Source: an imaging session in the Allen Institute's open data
# Somatostatin cells in visual cortex build up slowly to a changed image and are strongest once the mouse has acted

A mouse that has learned to spot a change of picture licks about 0.4 seconds after it happens. In the mouse described here, the somatostatin (Sst) inhibitory neurons of primary visual cortex changed their answer within that interval. A changed picture recruited them about 25 ms later than a repeated one, then drove them for longer and to a higher peak. Their largest response came on the third showing, a second and a half after the change, when the water had already been won. Even that response was modest beside what an ordinary film drew from the same cells. And one cell among them behaved in reverse: movement excited it and pictures shut it off.

## The cells and the experiment

Other work has established the outline of the circuit. Sst cells in the upper cortical layers collect excitation from nearby pyramidal neurons and return inhibition to pyramidal dendrites. Their excitatory synapses start weak and strengthen during a burst, so the inhibition they supply arrives with a delay (Stachniak et al., 2023, J Neurosci, in touch cortex). Sst cells and a second inhibitory class, the VIP cells, inhibit each other. Sst cells favour strong visual stimuli and VIP cells weak ones (Millman et al., 2020, eLife).

This Allen Institute session followed 18 Sst-labelled cells for 75 minutes in a male mouse nearly five months old. They lay 275 µm deep, around lower layer 2/3, in a patch about 350 by 400 µm. The calcium indicator GCaMP6f reported their activity 31 times a second. Activity is given as the percentage by which fluorescence exceeds its resting level; a silent cell reads 1–2% because of noise.

For an hour, one of eight natural images flashed for 250 ms every 750 ms. It repeated until it was replaced by another, and a lick at the change earned water. Occasionally a flash was omitted. Five minutes of grey screen came before and after the task, and ten repeats of a 30-second film ended the session.

The images were thoroughly familiar from 21 earlier sessions, so a "changed" image was merely different from the last one. The mouse caught 133 of 150 changes. It was also impulsive, licking at 7 of 21 sham changes and aborting 586 of 762 trials by licking early. It ran for only 2% of the task, but for half of the final ten minutes.

The images excited 17 cells, one only marginally, and suppressed the eighteenth. The 17 are called the driven cells below. Their yardstick is the response to a long-repeated image, meaning its seventh or any later showing, which was an average rise of 3.9%.

## A changed image brings a weak start and a strong finish

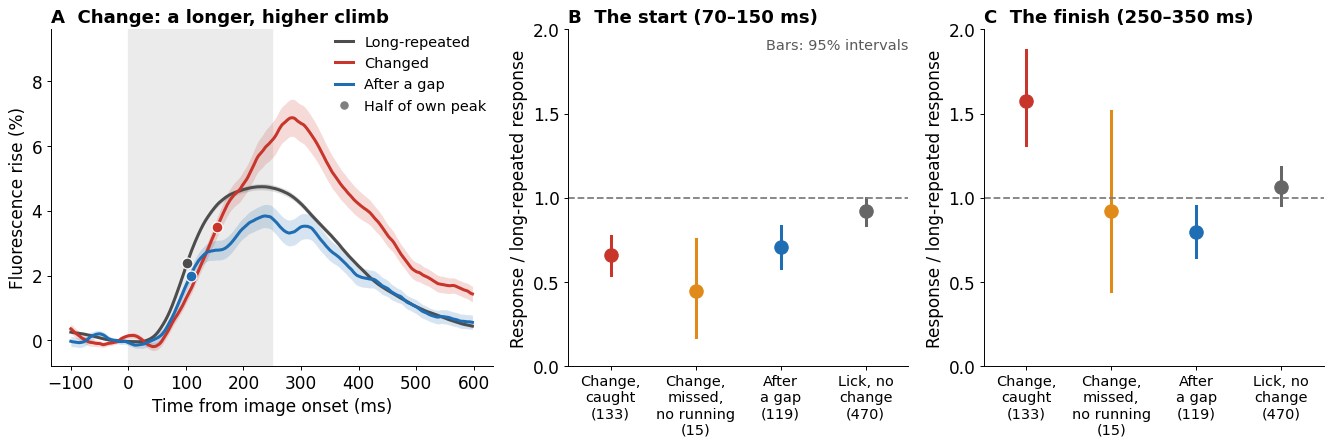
The driven cells reached half their peak 103 ms after a long-repeated image appeared, but 153 ms after a changed one (panel A; grey shading marks the image). The 95% interval for the shift was 40–60 ms. It appeared in 16 of the 17 cells, for all eight images and in each third of the hour. By the second showing most of it had gone, with a half-rise of 118 ms.

About half of the shift arose because the cells were climbing to a higher peak. They reached a fixed level, half the repeat response, only about 25 ms late (interval 16–34 ms), and had caught up by 185 ms. Between 70 and 150 ms their response was 35% smaller than to the same image when repeated, a shortfall that was clear in five cells. Between 250 and 350 ms it was 58% larger. The cells started weakly and then overshot.

The weak start did not depend on the mouse's choice (panel B). It was present on missed changes, and slight at most when the mouse licked at an unchanged image. Changes only came after a pause in licking, but the shortfall was still 30% against repeats that followed such pauses. It did not require a change, however. After an omission left the screen grey for 1.25 seconds, the returning image started almost as weakly, 29% below usual. A brisk start seems to need the same image to have been seen a moment before.

The overshoot was more particular (panel C). The image returning after a gap had none: its response stayed about 23% smaller than usual and kept its usual time to half-peak. A lick at an unchanged image added little. Nor was an overshoot evident on the 15 changes that the mouse missed without running (0.9 times the repeat response, against 1.6 on caught changes). It may therefore depend on the mouse noticing the change, though so few misses leave this uncertain.

The cells differed in how they finished. Over the whole first showing, ten responded more than to a repeat, by 1.3 to 2.2 times. Two responded clearly less, at roughly a quarter and a half of their repeat response, although the fading signal from the previous image exaggerates that drop. The ranking of cells held moderately well between random halves of the changes (rank correlation about 0.6). Most of these Sst cells thus favour change, and a small minority favour repetition.

The mechanism was not observed. One plausible account is that each image uses its own set of pyramidal inputs. Recent use leaves this pathway briefly primed but also adapted, so a fresh one starts slowly and then delivers more. The indicator could contribute too, by brightening more steeply on top of calcium left from the last flash; the surrounding Sst fibres showed the overshoot without the weak start. A possibly related effect is known for gratings seen over days: Sst cells in layer 4 respond more to familiar ones, and the cortical signs of familiarity take moments to emerge (Hayden et al., 2021, J Neurosci). It is a guess, but a testable one, that the weak start gives pyramidal dendrites a short spell of reduced inhibition just when a change must be detected. It cannot be enough for detection, since it also occurred on misses.

## The largest response comes after the decision

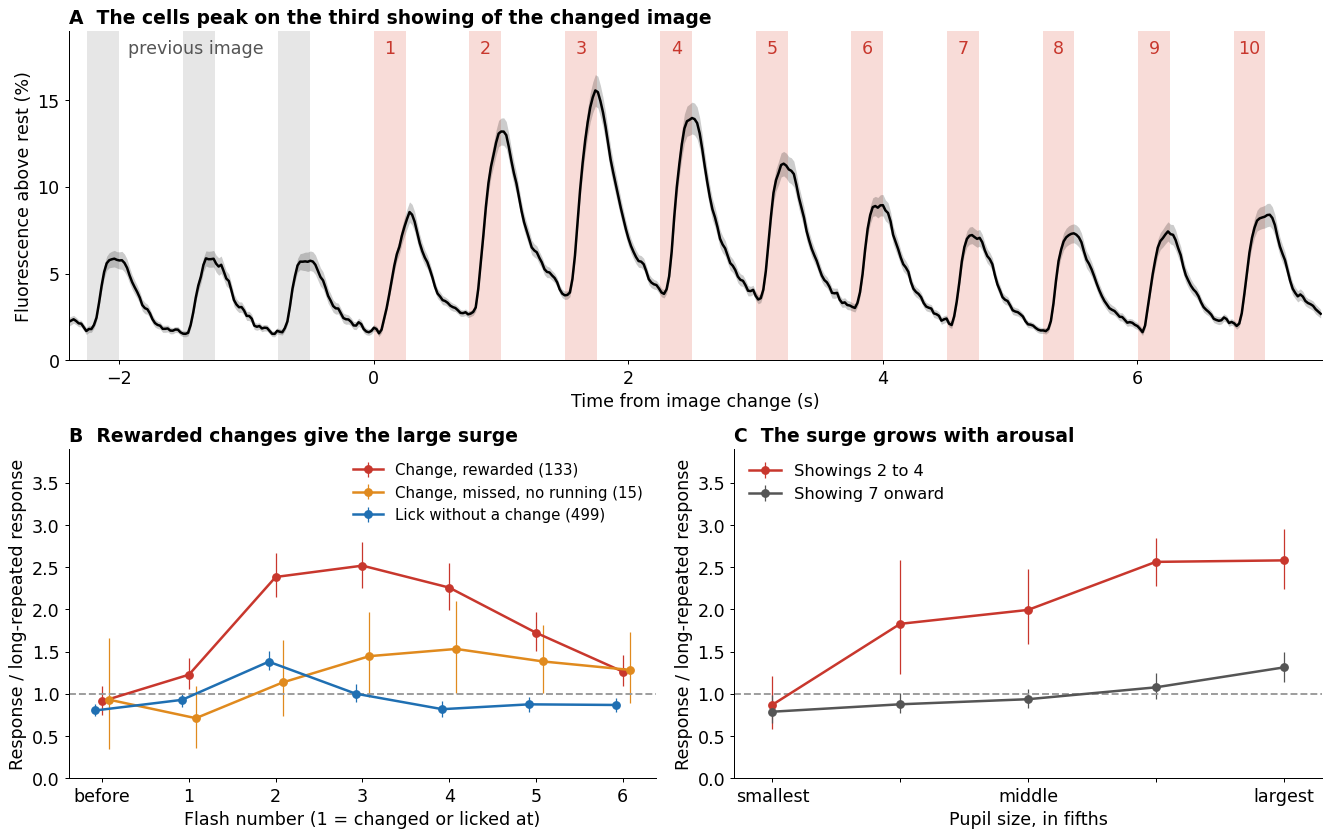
Simple adaptation would make the first showing the strongest. Here the first five showings gave 1.2, 2.3, 2.5, 2.3 and 1.7 times the long-repeated response (panel A). Nearly every driven cell peaked on the second or third showing. The surge took the form of taller flash-locked peaks, with much less rise between flashes, so the cells' visual response was being amplified. It was equally strong early and late in the hour, and persisted when the eye stayed near its usual position. A slower decline followed: when one image stayed for a long time, responses beyond its 25th showing were 30% below those on showings 7 to 15.

The surge coincided with drinking, shuffling on the wheel and an 8% widening of the pupil, and it depended heavily on that state. Showings two to four reached 2.4 times the yardstick after rewarded changes. After missed changes they reached 2.1 times, which at first suggests that reward is irrelevant. However, that figure rests on two misses during which the mouse was running. The other 15 gave only 1.4 times (panel B), and five with neither licking nor movement gave 0.8.

Arousal, as far as it could be measured, was not the whole explanation either. Unrewarded licks, far briefer than a drink, widened the pupil by 5% but lifted only the next flash, to 1.4 times. With the pupil at its largest, a recently changed image gave 2.6 times the yardstick and a long-repeated one 1.3. With the pupil at its smallest, both gave 0.8–0.9, though few recent changes fell in that range (panel C). Allowing for pupil, licking, wheel movement and brain motion together, showings two to four still exceeded the first by 1.3 to 1.5 times, down from about twofold.

The likeliest reading is that inputs which have not yet adapted meet a cortex made more excitable by reward and movement, and the two effects compound. Acetylcholine is a candidate, since it depolarises the main type of Sst cell and strengthens the inhibition it delivers (Obermayer et al., 2018, Nat Commun). Reward is also known to activate VIP cells across the cortex (Szadai et al., 2022, eLife), which alone would predict quieter Sst cells. Any such inhibition was outweighed here. Because nearly every change was rewarded, this session cannot cleanly separate reward from recency.

## Three of the eight images do most of the work

All 17 driven cells distinguished among the images, and the typical cell gave more than half its best response to three of them. Their preferences were lopsided in a shared way. Sixteen cells preferred one of the same three images, and the group's response ranged sixfold, from 1.2% for the weakest image to 7.4% for the strongest. Preferences largely held between the two halves of the hour (median correlation 0.66).

The cells nevertheless differed enough to carry image identity. Their joint response to one flash identified the image 54% of the time on held-out trials, against 12.5% by chance. That rose from 48% on the first showing to 70% on showings two to four. They described the picture best after the decision, when their responses were largest. The mouse also caught 16 of 17 changes to the image that drove them least, so strong activity in this patch was not required for a correct report.

Shared preferences would be expected if the cells pool overlapping pyramidal populations that view the same part of the scene. Their individual differences suggest that the pooling is not indiscriminate.

## A film drives the cells far harder than the task

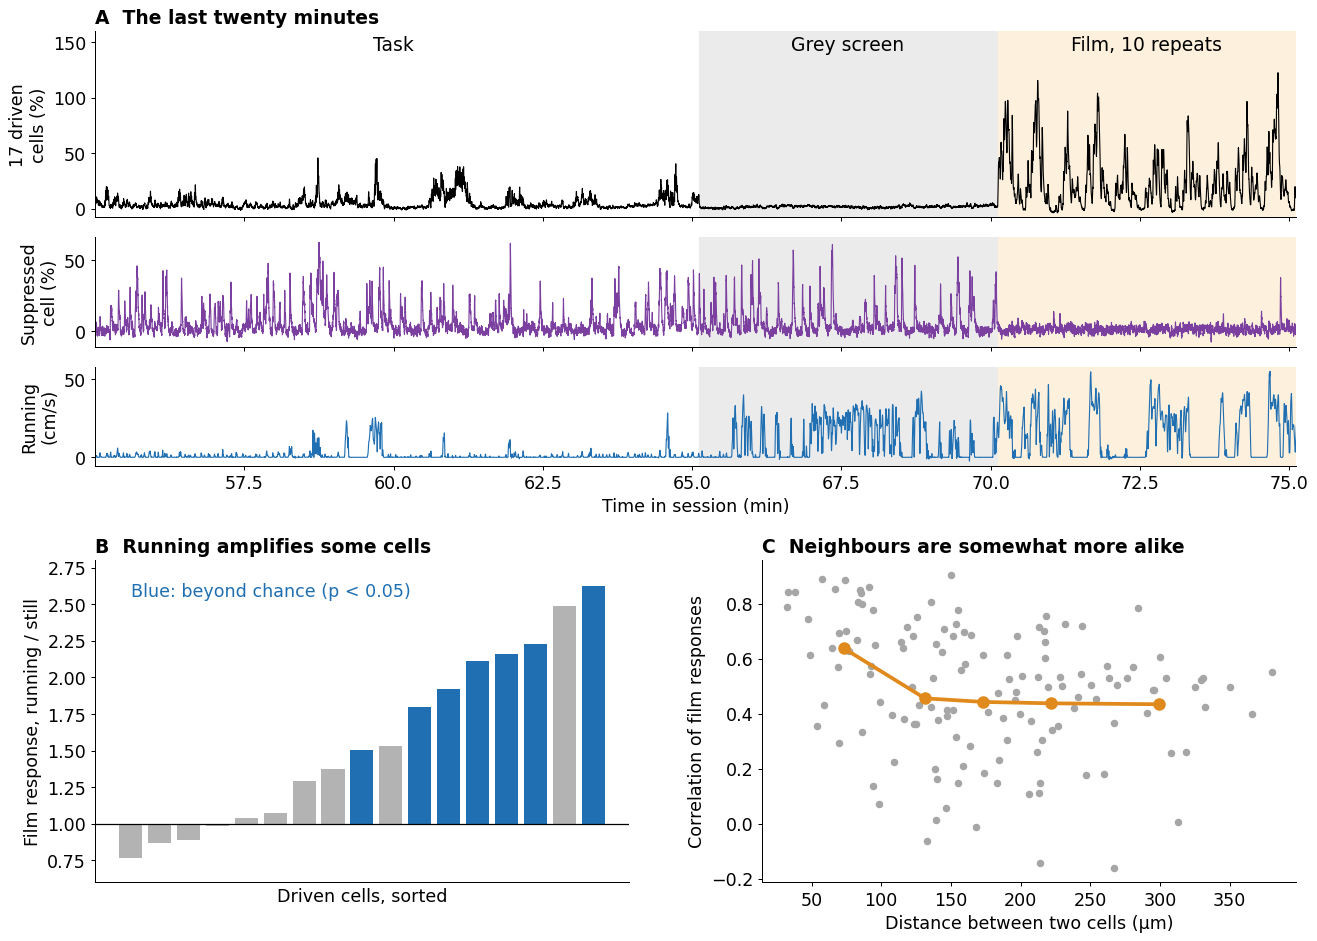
The driven cells averaged 4.5% during the task, 1.7% on the grey screen that followed, and 23% during the film (panel A). The median cell's peak in the film was 4.4 times its average response to its best image, even taking that image during the surge. Rare bursts in the task came closer, to about two-thirds of the typical cell's film maximum. Several cells that looked almost inert for an hour became vigorous. Their film responses were highly repeatable, with correlations of 0.70 to 0.99 between the averages of alternate repeats, and 14 of the 17 peaked within the same three seconds of the clip.

The mouse was more aroused by then, with a pupil nearly half as wide again as in the task. Arousal alone was not enough, for it ran just as much, with almost the same pupil, during the grey minutes when the cells were quiet. With running matched, the film's advantage over the task shrank from fivefold to about threefold: 14% against 4% at rest, and 32% against 11% while running. Part of that is simply exposure, since the task showed a picture only a third of the time. One guess for the higher peaks is that continuous, moving input sustains pyramidal firing long enough for the strengthening synapses onto Sst cells to take full effect. Slow accumulation of the calcium signal and the film's lesser familiarity may add to the contrast.

**Running amplifies vision but does not replace it.** During the final grey period the mouse ran 48% of the time, and 13 of the 17 driven cells produced no detectable calcium event at all. The small brightenings and dimmings that accompanied running matched each cell's slow drift in brightness, and probably reflect shifts of focus. In the opening grey period, when the mouse was calmer, brief movements did bring a small rise, from 1.9% to 3.4%, carried mainly by four cells.

With something to look at, movement mattered much more. In the task, long-repeated images gave responses 1.7 times larger when the wheel moved faster than 1 cm/s, mostly in shuffles around licks, than when it was still. All 17 cells shifted in that direction. In the film, comparing the same scenes, running multiplied responses by 0.8 to 2.6 depending on the cell, with a median of 1.5 (panel B). Tested singly, seven cells were significantly enhanced and none significantly reduced. With only ten repeats, the effect on the group average was not itself secure (p = 0.11).

This agrees with reports that running enhances Sst cells during visual stimulation but hardly excites them in darkness (Pakan et al., 2016, eLife). It differs from the excitation by running on a grey screen found by Dipoppa et al. (2018, Neuron). In this patch, running seems mainly to scale excitation that vision has already supplied.

**Neighbours are only somewhat more alike.** Film responses correlated at 0.64 for cells less than 100 µm apart and at 0.43 for cells more than 250 µm apart (panel C; p = 0.006). The difference survived full subtraction of the glow from surrounding fibres. In the task, the corresponding trends were too weak to trust, both for image preference (0.35 against 0.23) and for flash-to-flash fluctuations (0.24 against 0.15). Those fluctuations were positively correlated in 98% of pairs. A common drive appears to span the whole patch, with some additional input shared over about 100 µm.

## One cell behaves like a VIP cell

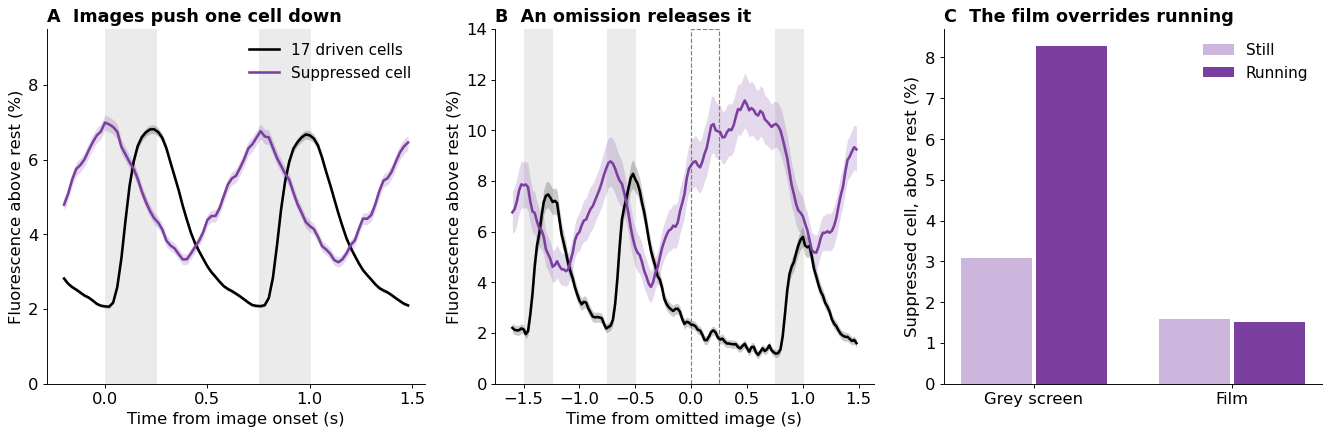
The eighteenth cell fell at each image and climbed again through the grey interval, peaking just as the next image arrived (panel A). When an image was omitted it kept climbing, to 10%, against 5% at the same moment after a real flash (panel B). The driven cells, apart from a slight rise in the marginal one, gave no response to omissions. The climb need not signal expectation, since release from suppression would produce it too.

Movement excited this cell. During the task its activity followed small wheel movements by about 0.6 seconds (correlation 0.51). On the grey screen it averaged 8.3% during running and 3.1% at rest, and was most active in the first three seconds of a run (12%, against 5% later). The film abolished the effect of running, leaving about 1.5% in both states (panel C), and cut its calcium events from eight a minute to one. This also argues against a motion artefact, because the mouse ran as much during the film as before it.

Inhibition from the driven cells is a natural explanation. The suppressed cell was twice as active during the image that drove them least as during the other seven (11.5% against 5.2%). It was no simple mirror of them, however. It too became active after rewards, and its second-to-second correlation with the group was slightly positive (0.09). It probably shares their arousal-related excitation while receiving the opposite visual signal.

Suppression by familiar images, a climb between flashes and a rise during omissions are the published signature of VIP cells in this task (Garrett et al., 2020, eLife). This cell could be an unusual Sst subtype or a cell of another class. The mouse line does label a few percent of other interneurons, although the documented strays are fast-spiking parvalbumin cells (Hu et al., 2013, Front Neural Circuits). The cell was dim, and activity alone cannot settle its identity.

## What the session suggests

In this one patch of one trained mouse, Sst activity reflected three things: how well the picture suited the cells, whether the same picture had just been seen, and how roused the animal was. The image alone predicted only 8% of the flash-to-flash variation in the group's response on held-out trials. Adding recent history and behavioural state raised that to 28%, leaving most of it unexplained.

A change reliably reshaped the response, with a weak start that a mere gap also produced and a strong finish that it did not. The surge that follows is large, but its causes are entangled. Neither pyramidal cells nor inhibition itself were recorded, so the consequence remains a conjecture: Sst cells may ease their hold on pyramidal dendrites for about a tenth of a second when an image has not just been seen, then restrain them most firmly once the mouse has made its choice.

